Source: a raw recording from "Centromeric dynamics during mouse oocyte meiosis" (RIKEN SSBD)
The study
The collection holds confocal time-lapses of mouse oocytes in meiosis, concerning SUMO, PIAS ligases, Sgo2 and PP2A at centromeres, and centromeric cohesion.

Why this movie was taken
It is one of several raw recordings of oocytes expressing dominant-negative PIAS tethered to kinetochores as a Rec8 fragment-CENP-C fusion. Here the fragment is, by its name, non-cleavable ("nc"; "mut" in the file name probably means the same); sister recordings use a cleavable one. Left: fluorescence, a maximum projection of 10 planes 2.6 µm apart, so depth is lost and signal outside the stack is missed. Green is mNeonGreen on the fusion; magenta is H2B-mCherry (chromosomes). Right: transmitted light, middle plane only. Field 30 µm, 0.119 µm per pixel. 147 frames, about 6.02 min apart, 0 to 879 min; the meiotic stage at time 0 is not recorded. Whole-field jumps are probably the microscope re-centring. Images are smoothed, gamma 0.8, with one fixed contrast per channel for this movie, so a weak channel can show mostly background; bleaching is uncorrected. The recording was not selected for what it shows.

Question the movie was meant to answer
With this fusion present, how do the chromosomes behave over the recording, and where and when, if at all, is the green signal detectable? (Inferred from the record, which states no question.)

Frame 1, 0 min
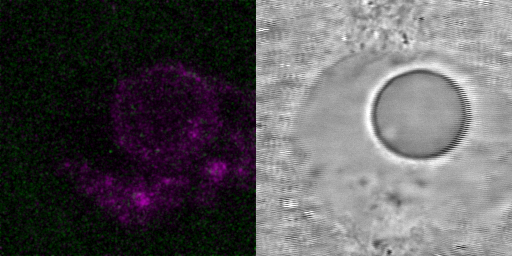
The oocyte is still in prophase I arrest: its nucleus, the germinal vesicle, is intact, with a smooth nucleoplasm bounded against granular cytoplasm and one large, compact nucleolus about 11 µm across. H2B-mCherry marks diffuse chromatin that forms a rim around the nucleolus, as in the surrounded-nucleolus state typical of fully grown oocytes, and a broader mass with brighter clumps, probably heterochromatin, lying away from it toward the nuclear edge. No individual bivalents are resolved yet.

Normally, Cdk1 activation breaks down the nuclear envelope, chromosomes condense into bivalents, and a spindle aligns them over several hours. Separase then cleaves Rec8 on the arms, so homologues part and a polar body forms, while Sgo2-PP2A keeps centromeric Rec8 uncleaved to hold sister chromatids together until meiosis II.

The experiment tethers dominant-negative PIAS, intended to block SUMO ligation, to kinetochores through CENP-C; the Rec8 linker, apparently non-cleavable, should keep it there even after separase acts. The test is whether chromosomes still condense, align and separate. For now no centromere foci of the mNeonGreen fusion appear on the chromatin. The same channel carries a faint diffuse signal that is about three times weaker over the nucleus than over the cytoplasm, so the fusion has probably been made but is held outside the nucleus; cytoplasmic autofluorescence would look similar at this point.

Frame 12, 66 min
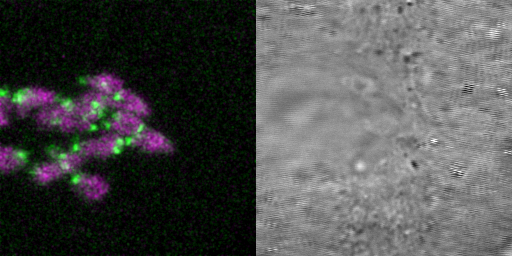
The oocyte has resumed meiosis, and its nuclear envelope becomes leaky between 30 and 36 min. Through 30 min the nucleolus and its H2B rim are still present and the fusion's diffuse signal stays out of the nucleus; at 36 min the nucleolus is gone and that signal over the nucleus has risen several-fold, toward the cytoplasmic level. This fits Cdk1-driven germinal vesicle breakdown, although part of the nuclear boundary can still be seen at 36 min, and the smooth nucleoplasm then shrinks as granular cytoplasm closes in. The chromatin gathers into an arc of clumps by 36-42 min, then resolves by 54-66 min into short, thick bodies, probably condensing bivalents. Compaction would also explain the brighter H2B.

The fusion becomes detectable as faint patches on chromatin at 42 min, one interval after entry, and as discrete, often paired foci by 54 min. Many lie at chromosome ends or edges, as expected for kinetochores on telocentric mouse chromosomes. The order, entry first and foci next, suggests that a cytoplasmic pool loads onto centromeres once the envelope opens; kinetochore maturation could also help the foci grow. So the dominant-negative fusion does not prevent condensation. The chromosomes are not yet aligned, consistent with early prometaphase.

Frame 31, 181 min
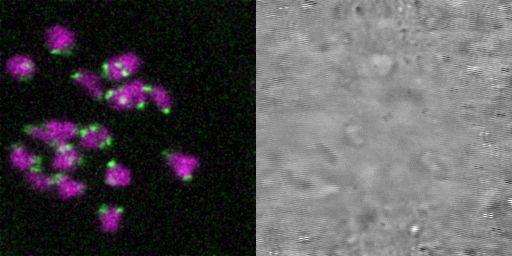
The bivalents individualise and spread out but do not congress, so the oocyte remains in prometaphase. The crowded cluster loosens from 84 min, and by 120 min most chromosomes are separate bodies scattered around a central group. Many outer ones then have their fusion foci facing inward and their arms outward, as expected if microtubules from a central, still unpolarised array hold kinetochores while pushing arms outward. The spindle is unlabelled, so this is inferred.

From 144 min, several bivalents are elongated with foci at opposite ends, suggesting that homologous kinetochores are being pulled apart. Their axes differ, and at 181 min they still span about 20 by 26 µm with no plate. Wild-type oocytes also align slowly, so this is not yet a defect.

The fusion stays at kinetochores, with no clear spread onto arms. Its signal peaks at about 72-90 min, and the summed amount on chromatin then falls by about 40% by 181 min while H2B does not fade; bleaching of mNeonGreen or real loss could explain this.

A thin, smooth boundary outlines the clear zone at 72-90 min and is gone by about 102 min. Fusion-bearing chromosomes already lie inside it, so it is probably remnant membrane rather than a closed envelope.

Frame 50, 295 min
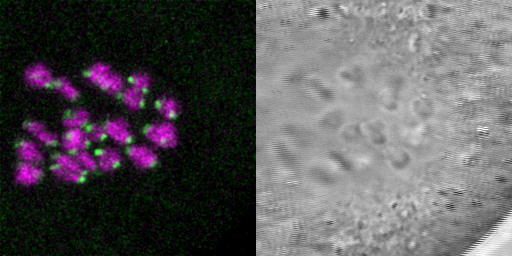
The oocyte is probably converting its central microtubule mass into a bipolar spindle, so this is still prometaphase, now with order along one axis. At 199 min several central bivalents already stretch in parallel, with fusion foci at opposite ends, as expected when homologous kinetochores are pulled toward opposite poles while arm cohesion holds the pair together. Outer chromosomes draw in mainly between 217 and 277 min, narrowing the group from about 24 to 14 µm in one direction. By 295 min many bivalents share that tilt, but some rounded ones lack clear end-on foci, and the set remains scattered along the shared axis with no plate.

The granule-poor zone around them fits spindle exclusion of organelles, though tubulin is unlabelled. The cell edge enters the field from 241-259 min, which could mean early migration toward the cortex or a focus change.

The fusion stays at kinetochores, and no homologues have separated. Since wild-type alignment also takes hours, a defect cannot yet be called.

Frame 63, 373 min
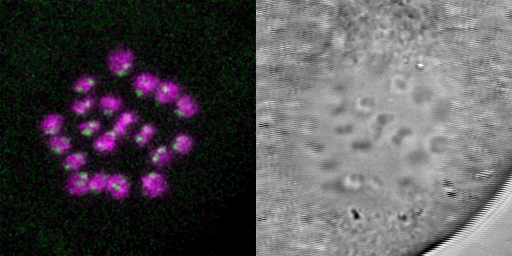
The oocyte is still in meiosis I with its homologues paired, and its spindle has probably turned until we look nearly down its axis. Through 319 min the bivalents lie oblique, with fusion foci at opposite ends. By 337 min many look rounder, and from 349 min most foci overlie the chromatin, as expected if homologous kinetochores now face up and down. Between 355 and 367 min the whole set also turns by about 20° within the view, keeping its neighbours, as one linked structure would.

At 373 min about 20 compact bodies form a rosette roughly 17 by 19 µm, with several inside the ring. Twenty matches the mouse bivalent number, so homologues have not visibly separated. Many bodies also appear in the single transmitted-light plane, which favours a disc or belt around the equator over a deep scatter. This suggests substantial congression despite the fusion, but the projection cannot prove a tight plate, and a few bivalents still lie tilted, with foci side by side.

The foci look fainter; overlap with chromatin, bleaching or real loss could each contribute.

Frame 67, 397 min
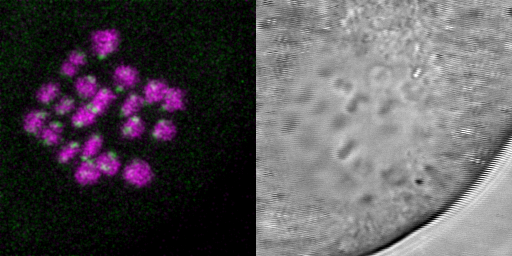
The oocyte stays in meiosis I, with its bivalents paired and jostling rather than separating. About 20 bodies can still be counted at 397 min, and the set still spans roughly 17-20 µm. The bivalents keep their general arrangement but change tilt within single 6-min intervals. At 379 min several have fusion foci at their upper and lower ends, and by 391-397 min a subset on the lower left shares an oblique axis. This would fit a spindle rocking while microtubules keep homologous kinetochores under opposing tension. The larger, rounder bivalents lack clear end-on foci and are probably seen more nearly along their axis.

This mixture of tilts weakens the earlier view straight down the spindle: an oblique view, or incomplete bi-orientation, fits equally well, and a tight plate remains unproven.

The fusion stays on kinetochores. Its foci look stronger at 379 min than at 373 min, then weaken again, so orientation or depth makes them flicker. The flicker rides on a slow decline: the brightest foci are now roughly half as bright as at their peak at 72-84 min, while H2B has not faded. Bleaching of mNeonGreen or gradual loss of the fusion would each explain that.

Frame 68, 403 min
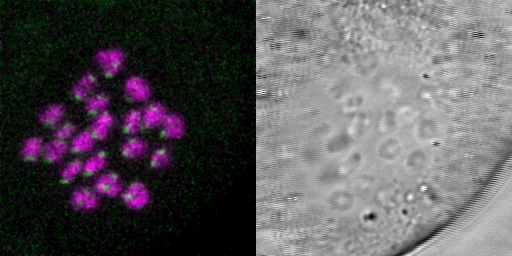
The oocyte remains in meiosis I, with 20 bodies still countable, so its homologues remain paired. The bivalents keep much the same neighbours and overall spread. Most of their shared displacement matches that of the cell edge, so it is re-centring or oocyte drift rather than spindle migration.

Relative to one another, individual bivalents shift by about 1 µm and tilt. More of them now have fusion foci at opposite ends along a similar oblique axis, including one in the upper left and one at the right margin that looked rounder at 397 min. This is what microtubules pulling homologous kinetochores toward opposite poles would produce, probably with a small rocking of the spindle. Several large, round bivalents still lack clear end-on pairs.

About a dozen bodies now show in the single transmitted-light plane, supporting a fairly shallow layer of chromosomes, though the imaged depth may have changed. The fusion persists at kinetochores, and nothing yet indicates anaphase.

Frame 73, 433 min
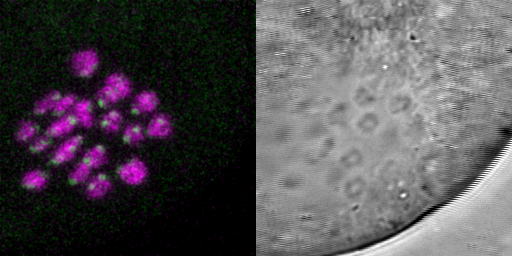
The oocyte remains in meiosis I, and its chromosome set swings as one body by roughly 25° between about 409 and 433 min, without anaphase. As it turns, several bivalents on the left stretch into parallel rods with fusion foci at or near both ends, as expected when microtubules pull homologous kinetochores toward opposite poles while arm cohesion resists. A rocking or rolling spindle that brings existing bi-orientation into side view would explain both changes, though some bivalents may also be newly coming under tension. A long body at 415 min looks like two bivalents end to end, with extra foci between them, rather than homologues parting.

Several rounder bivalents keep foci over or near the chromatin. The topmost becomes more isolated, and the set still spans about 18 µm with no tight plate. Only 18-19 bodies resolve at 433 min, probably because neighbours overlap.

The chromosomes' distance from the cell edge changes little, giving no clear sign of spindle migration. The fusion remains on kinetochores, with no sustained loss over this interval.

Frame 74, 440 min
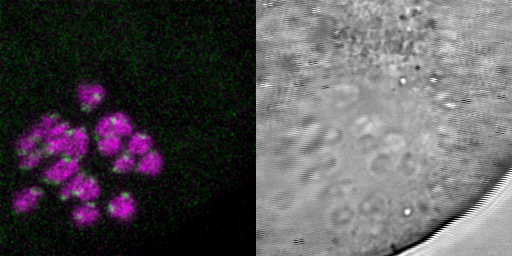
The oocyte stays in meiosis I with its homologues paired, and the chromosome set now turns back as a unit, by very roughly 10°, in the sense opposite to its swing at 409-433 min. The cell edge makes most of the large shared shift too, so that part is re-centring or drift. Relative to the whole set, the top bivalent moves right, the right-hand ones down, the bottom ones left and the left-hand ones up. The rods on the left lie flatter, too. Linkage through one spindle would explain this, although the whole oocyte may have rolled.

Neighbours also close up, and the left group overlaps too much for a reliable count. The two bivalents lying end to end at 433 min now sit largely side by side, supporting the earlier view that they were not homologues parting. The large round bivalent at lower right now shows two clear fusion foci, probably from tilting.

The fusion remains on kinetochores. Neither a tight plate nor anaphase is visible.

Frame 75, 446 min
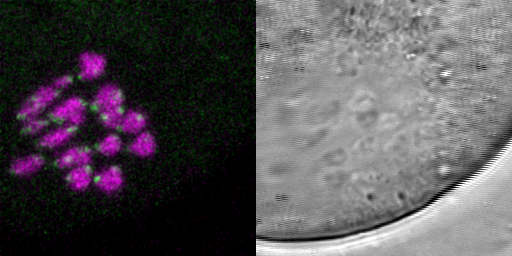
The oocyte remains in meiosis I. Its bivalents are still paired and under tension, and the chromosome set continues the turn seen at 440 min. The large upward shift is shared by the cell edge, so it is mostly re-centring or drift. Relative to that shift, the right-hand bivalents move down, the left-hand ones up and the top one right, a further turn of very roughly 5-10° in the same sense. This again fits linkage through one spindle, or rolling of the whole oocyte.

The crowded left group resolves into slender parallel rods, several with fusion foci at both ends, as expected of bi-oriented bivalents now seen more side-on. Some foci elsewhere sit at or just beyond the chromatin edge, notably beside the large lower-right bivalent, probably because kinetochores are being pulled outward. Rounder bivalents persist on the right, and the top one has lost its clear pair of foci, probably by tilting.

The fusion remains on kinetochores. Overlap prevents an exact count, but no set of homologues moves apart, and no tight plate forms.

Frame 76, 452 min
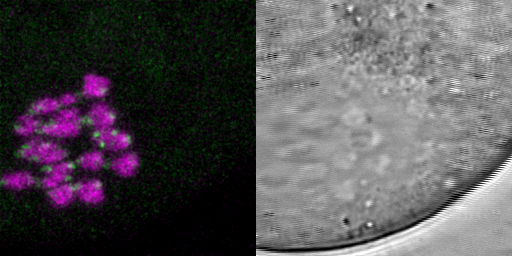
The oocyte is still in meiosis I with its homologues paired, and the chromosome set turns again in the same sense, by roughly another 5-10°. The bottom edge of the cell shares most of the downward shift, and the lowest bivalents keep about the same distance from it, so spindle migration is not evident. The top bivalent moves right relative to the lower ones, and the left-hand rods lie flatter. The turns since 433 min now add up to about 20-25°, roughly undoing the opposite swing of 409-433 min, so the set has rocked rather than turned steadily in one direction. Spindle rotation and rolling of the whole oocyte remain indistinguishable.

On the right, two neighbouring bivalents now show two fusion foci facing inward and two at the opposite side. They are probably bi-oriented bivalents tilted into side view, which suggests that some rounder bodies were also under tension.

On the left, rods have crowded together and their foci blur, probably through overlap or depth. The fusion remains on kinetochores; no tight plate or anaphase is visible.

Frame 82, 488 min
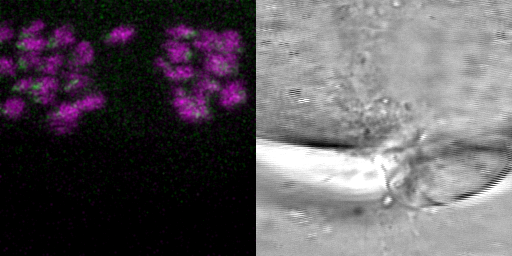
The oocyte enters anaphase I, and most homologues have probably separated despite the fusion. From 458 to 476 min the bivalents pack closer and line up along a more common axis, never forming a tight plate. At 482 min the set stretches along that axis, with fusion foci on the leading edge of the outermost chromosomes, as expected when kinetochores pull poleward. By 488 min two groups stand about 18 µm apart centre to centre, so most of the parting takes one or two intervals. Probably APC/C activation released separase to cleave arm Rec8.

One elongated body lies between the groups, probably a laggard, though whether it is a homologue or an intact bivalent is unclear. The cortex folds in near the midzone beside a rounded bulge, suggesting furrowing and polar body formation, although the field also jumped and the right-hand chromosomes are not inside the bulge.

The fusion persists on some chromosomes as blurred, weaker patches. Cropping and overlap prevent counting, so sister cohesion cannot be judged.

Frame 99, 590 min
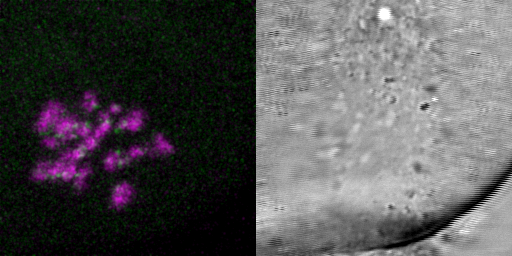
The oocyte finishes anaphase I, starts to cut off what is probably its first polar body, and moves, apparently without a nucleus re-forming, into probable prometaphase II. At 494-500 min a furrow cuts inward between the two chromosome sets, and the outgoing set comes to lie over the rounded lobe beyond it. The lagging body goes with the set that stays: its fusion focus is at the end facing that set, and it lies beside it by 500 min. One leading kinetochore end suits a single homologue drawn to that pole better than an intact bivalent. By 524 min the retained set is a crescent about 11 µm across, as in telophase I, with fusion foci mainly along its convex edge, facing the cell interior, where an inner spindle pole would lie. The outgoing set has by then left view, so final abscission is not seen.

The crescent loosens from 554 min, breaks into clumps by 572 min and spreads as separate bodies over about 17 by 14 µm by 590 min, probably as a new spindle forms. At 572 min some bodies show foci between two lobes, as expected of sister chromatids still joined near their centromeres, but overlap prevents counting or proof of cohesion.

The fusion therefore persists on chromosomes after anaphase I. Its summed signal on them rises about 1.5-fold from 524 to 542 min, then falls by half by 572 min, while summed H2B does not fall. Crowding and depth alone would not do this, so some fusion probably gathers on the chromosomes in telophase and leaves them as they disperse.

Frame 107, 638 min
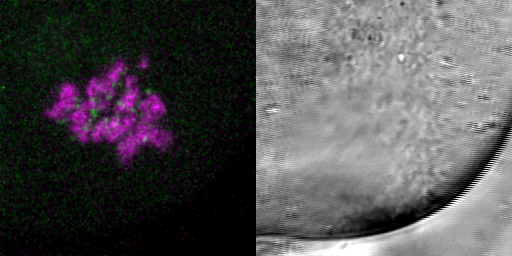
The oocyte continues what is probably prometaphase II, gathering its chromosomes into a ring that then packs together without forming a clear plate. From 596 to 608 min the scattered set draws in to a rosette about 14 µm across, with many arms pointing outward and fusion foci mostly on inner edges. Microtubules of a central spindle holding kinetochores while pushing arms outward would produce this layout, though the spindle is unlabelled.

Roughly 17-20 bodies can be distinguished at 608-614 min. This fits 20 chromosomes with sister chromatids still joined better than 40 scattered chromatids, but overlap prevents proof.

By 632 min the gaps close, then the set lies as an oblique, irregular mass at 638 min, probably through congression combined with spindle tilting. A small body at the upper edge could be a chromosome or a lone chromatid.

The fusion persists as faint foci within the mass; no anaphase II is visible.

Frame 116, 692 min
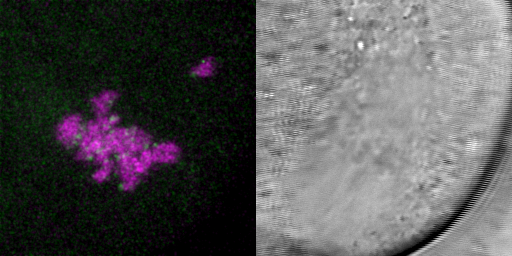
The oocyte is still probably in prometaphase II, and its chromosomes now form a rough, band-like plate while one or two bodies stray off it. They reopen into a rosette about 14 µm across at 650 min, so the packing at 638 min was partly tilt and overlap. By 656-662 min several bodies lie as parallel rods. By 686-692 min most form an irregular band about 14 µm long, with arms still protruding. Congression and the spindle turning into side view probably both contribute: a granule-poor zone now extends on both sides of the band, roughly across it, as expected of the unlabelled spindle.

The stray chromatin appears step by step on one side. A small body sits just off the set at 656-662 min, two lie there at 668 min, and one is dim and about 11 µm from the plate's centre at 674 min. At 680 min two bodies lie end to end about 10 and 12 µm out, with a fusion focus between them; at 686 min they are about 7 µm apart, and by 692 min only the outer one remains separate, about 14 µm out. They could be the two chromatids of one chromosome whose centromeres have parted, or two chromosomes that briefly met. Each holds roughly half to three-quarters of the H2B expected for an average chromosome, which does not decide this because mouse chromosomes differ widely in size.

The fusion persists as faint foci on the band and on the strays. No anaphase II is visible.

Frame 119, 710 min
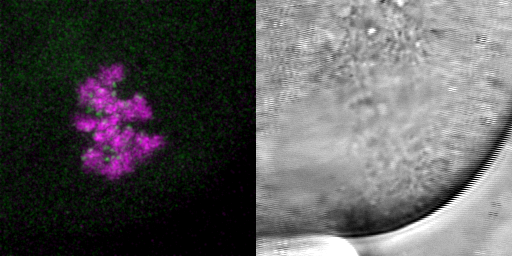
The oocyte is probably turning its meiosis II spindle and drawing the stranded chromosome or chromatid back toward the others. Between 692 and 710 min the chromosome band swings by roughly 40-50°, and the granule-poor zone flanking it turns in the same sense, as expected if one spindle rotates or the whole oocyte rolls.

The isolated body turns with them, staying on about the same side of the band. Its distance from the band's centre also falls, from about 13 µm to 11-12 µm at 698 min and 9-10 µm at 704 min. At 698 min its fusion focus faces the band, which suits a kinetochore leading toward the equator along microtubules. By 710 min it is no longer separate. A body protruding on that side may be it, but departure from the imaged depth, or foreshortening by tilt, could also contribute.

The band stays ragged, about 13 µm long, with protruding arms. The fusion persists as small foci, mostly within it, with no sign of anaphase II.

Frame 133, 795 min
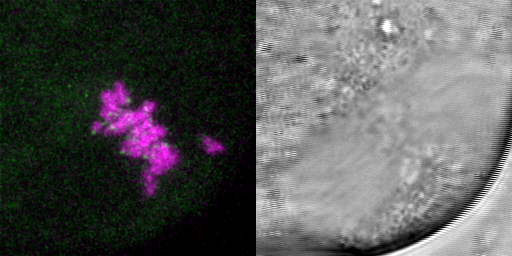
The oocyte is probably holding its chromosomes in a ragged metaphase II-like state, with a few repeatedly leaving the equator toward either side. The band narrows to about 14 µm long by roughly 5-7 µm wide at 795 min, and granule-poor zones flank it, with faint striations running roughly across it. This suggests a bipolar spindle seen more from the side, though some narrowing may be tilt.

A body lies about 7 µm from the band's centre at 716-722 min, so the approach at 698-704 min did not end in stable alignment if this is the same body. At 728 min two smaller bodies lie in its place, each with a fusion focus at the end facing the band, and together they hold about the H2B of the one at 722 min; by 734 min one is left. Sister chromatids coming apart would give this, but so would two strays overlapping at 722 min. Another body protrudes from, then detaches on, the opposite side at 741-759 min. The first side has a stray again from 771 min, about 7 µm out, 11-13 µm at 777-783 min and 9 µm at 795 min, and at 777-789 min strays lie on both sides at once. Lone chromatids without a sister, or unstable attachments of whole chromosomes, could explain this.

The fusion persists as faint foci in the band, not clearly on the distant body at 795 min. No anaphase II is visible, consistent with normal metaphase II arrest.

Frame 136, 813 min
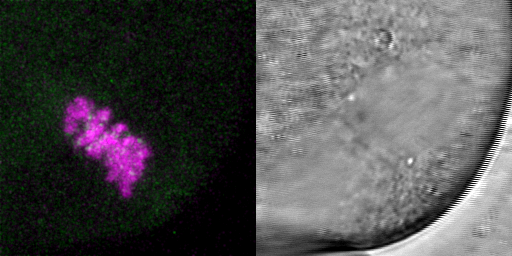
The oocyte keeps its metaphase II-like plate ragged and dynamic, with chromosomes leaving and probably rejoining it. The body about 9 µm off the band at 795 min is no longer separate by 801 min. It could have travelled that far in 6 min along spindle microtubules, but it could also have left the imaged depth.

At 807 min the band broadens, and a different-looking piece lies beyond its lower end, offset toward the opposite spindle half. Its fusion focus faces away from the band, toward that side, and a small body at the plate's left edge also has its focus outward. Poleward-leading kinetochores would suggest chromosomes or lone chromatids attached to one pole only. By 813 min neither is separate, and the band is again narrow, about 13 µm long, with arms projecting from one side. Changing tilt and depth probably contribute to this.

Granule-poor zones still flank the plate, supporting a persistent bipolar spindle. The fusion remains as faint foci on it, and no chromosome sets part.

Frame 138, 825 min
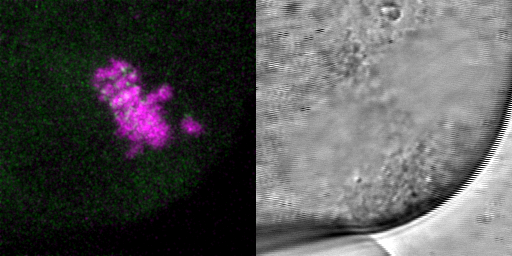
The oocyte still holds a metaphase II-like plate that cannot keep all its chromosomes at the equator. By 819 min a detached body again lies about 7-8 µm from the plate's centre, beyond one end and on the cortex-facing side. It stays about that far away at 825 min, so it is neither clearly rejoining nor moving to a pole. Its abrupt appearance could mean rapid movement along microtubules or entry into the imaged depth. A faint fusion patch lies on its upper, partly plate-facing edge, too weak to establish attachment.

Another body on the same side projects farther on a thin chromatin stalk by 825 min, perhaps an arm pushed outward or a chromosome beginning to leave. The plate broadens at 819 min with dim bodies on its other flank, then is narrower and about 12 µm long, so tilt probably contributes.

Granule-poor zones persist on both sides, and fusion foci remain clearest near the plate's upper end. No two chromosome sets part, so anaphase II is not visible.

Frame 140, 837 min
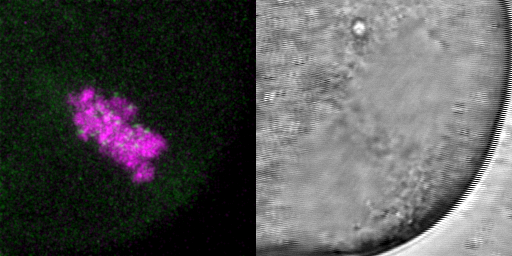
The oocyte keeps its metaphase II-like state, and its plate recovers the stray chromatin at least for now. The body detached at 825 min is replaced by 831 min by a tapering projection at the plate's cortex-near end, and no body is separate by 837 min, though a lobe still protrudes from that end. Rejoining along spindle microtubules is likely, but the plate also turns by roughly 15-20°, so projection could hide a stray. The stalked body is drawn close to the plate by 831 min, favouring a tethered chromosome or arm over one leaving.

At 831 min the plate's upper half resolves into parallel rods lying across its length, roughly pole to pole, as expected of chromosomes aligned by a bipolar spindle. They merge again by 837 min, with a dim body on the cortex-facing flank.

Fusion foci lie along the plate's interior and on that flank, showing persistence at kinetochores. Granule-poor zones still flank the plate, and no chromosome sets part.

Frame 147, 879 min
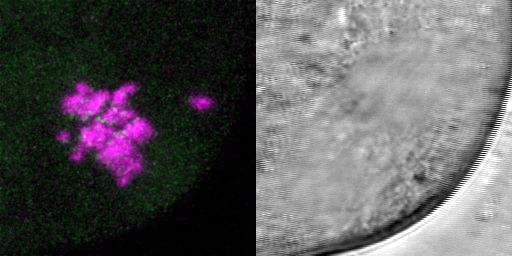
The oocyte ends the recording with its metaphase II-like plate loosening rather than separating into two sets. Between 837 and 879 min the plate widens from about 6 to 9 µm while staying roughly 14 µm long. It gains projecting chromosomes by 849-855 min and splits into clumps with gaps by 873-879 min. Spindle tilt could widen it, but the recurring strays suggest unstable alignment too.

On the cortex-facing side, a body is detached by 861 min, about 8 µm from the plate centre, with a faint fusion focus at one end, and is dimmer at 867 min. At 873 min there are two, one about 8 µm out at the plate's edge and one 11-12 µm away; only a far one remains at 879 min. A small body is also detached on the opposite side at 879 min. These may be chromosomes or lone chromatids moving along microtubules, though depth changes prevent tracking.

Faint fusion foci persist, mainly in the plate's interior, with none clear on the far stray at 879 min. The fusion thus stays on chromosomes through anaphase I without preventing it; whether it caused the misalignment, or weakened sister cohesion, cannot be settled without controls.

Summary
The oocyte began in prophase I arrest, with an intact germinal vesicle and chromatin around its nucleolus. The nucleus became permeable and the nucleolus vanished between 30 and 36 min; a remnant boundary lasted to about 90-96 min. Chromatin condensed into bivalents, which scattered, then came under opposing tension from about 144-199 min, as expected when spindle microtubules pull homologous kinetochores apart while arm cohesion resists. About 20 paired bodies remained at 373-403 min. The set rocked by roughly 25° at 409-433 min and back by 452 min, then packed together but formed no tight plate. At 482-488 min most homologues separated, probably through separase cleaving arm Rec8. By 500 min a furrow lay between the sets, the outgoing one lying over a probable polar-body lobe, and one laggard had joined the retained set. That set compacted by 524 min and, without visible nuclear re-formation, dispersed by 590 min into probable prometaphase II. It formed a ragged plate by 686-692 min, from which bodies repeatedly strayed to both sides. By 879 min the plate had loosened, with no visible anaphase II. The spindle was unlabelled, so its actions are inferred.

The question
The movie answers this partly. At first the fusion's channel showed only a faint diffuse signal, kept out of the nucleus. This signal entered at 36 min, and the fusion appeared on chromatin at 42 min and formed discrete foci by 54 min. Foci at opposite bivalent ends (199, 452 min) indicate kinetochores. They peaked at 72-90 min and dimmed to less than half by anaphase I (488 min), through bleaching or loss. They brightened briefly in telophase (530-548 min) and stayed faint but detectable in the meiosis II plate (710, 879 min). Chromosomes condensed, bi-oriented at least partly and separated at anaphase I, so the fusion blocked none of these outright. Alignment stayed loose in both divisions. Strays from the meiosis II plate also occur in two sister oocytes with the non-cleavable fusion, while two with the cleavable one keep none over their last 4 h. That points to the persistent tether, but numbers are few, no recording lacks the fusion, and none reports SUMOylation or sister cohesion.

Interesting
1. Anaphase I began without a tight plate (476-488 min). The checkpoint responds weakly to a few misaligned chromosomes in mouse oocytes (PMC3898714), so this need not be a defect. Confidence is moderate, because tilt could hide a plate. Image tubulin and Mad2 in fusion and control oocytes, with finer z-sections.

2. Bodies repeatedly lay off the meiosis II plate, and twice a pair appeared: end to end with a focus between them before parting (680-686 min), and in place of one body of about their combined H2B content (722-728 min). Sister chromatids separating early would explain this; partly degrading Rec8 in mouse eggs also gives chromatids that disperse and often realign (PMC9858517). Whole chromosomes with unstable attachments remain possible. The strays are clear; their identity is not. Spread chromosomes at the end, count centromeres and stain Rec8 and Sgo2.

3. The diffuse cytoplasmic signal around the chromosomes roughly doubles between meiosis I and 879 min, while kinetochore foci stay faint. Its early exclusion from the nucleus and entry at 36 min suggest a soluble fusion pool rather than autofluorescent organelles. Continued translation, or limited kinetochore binding, could explain the rise. Confidence is moderate. Compare uninjected oocytes and photobleach kinetochores to measure exchange.

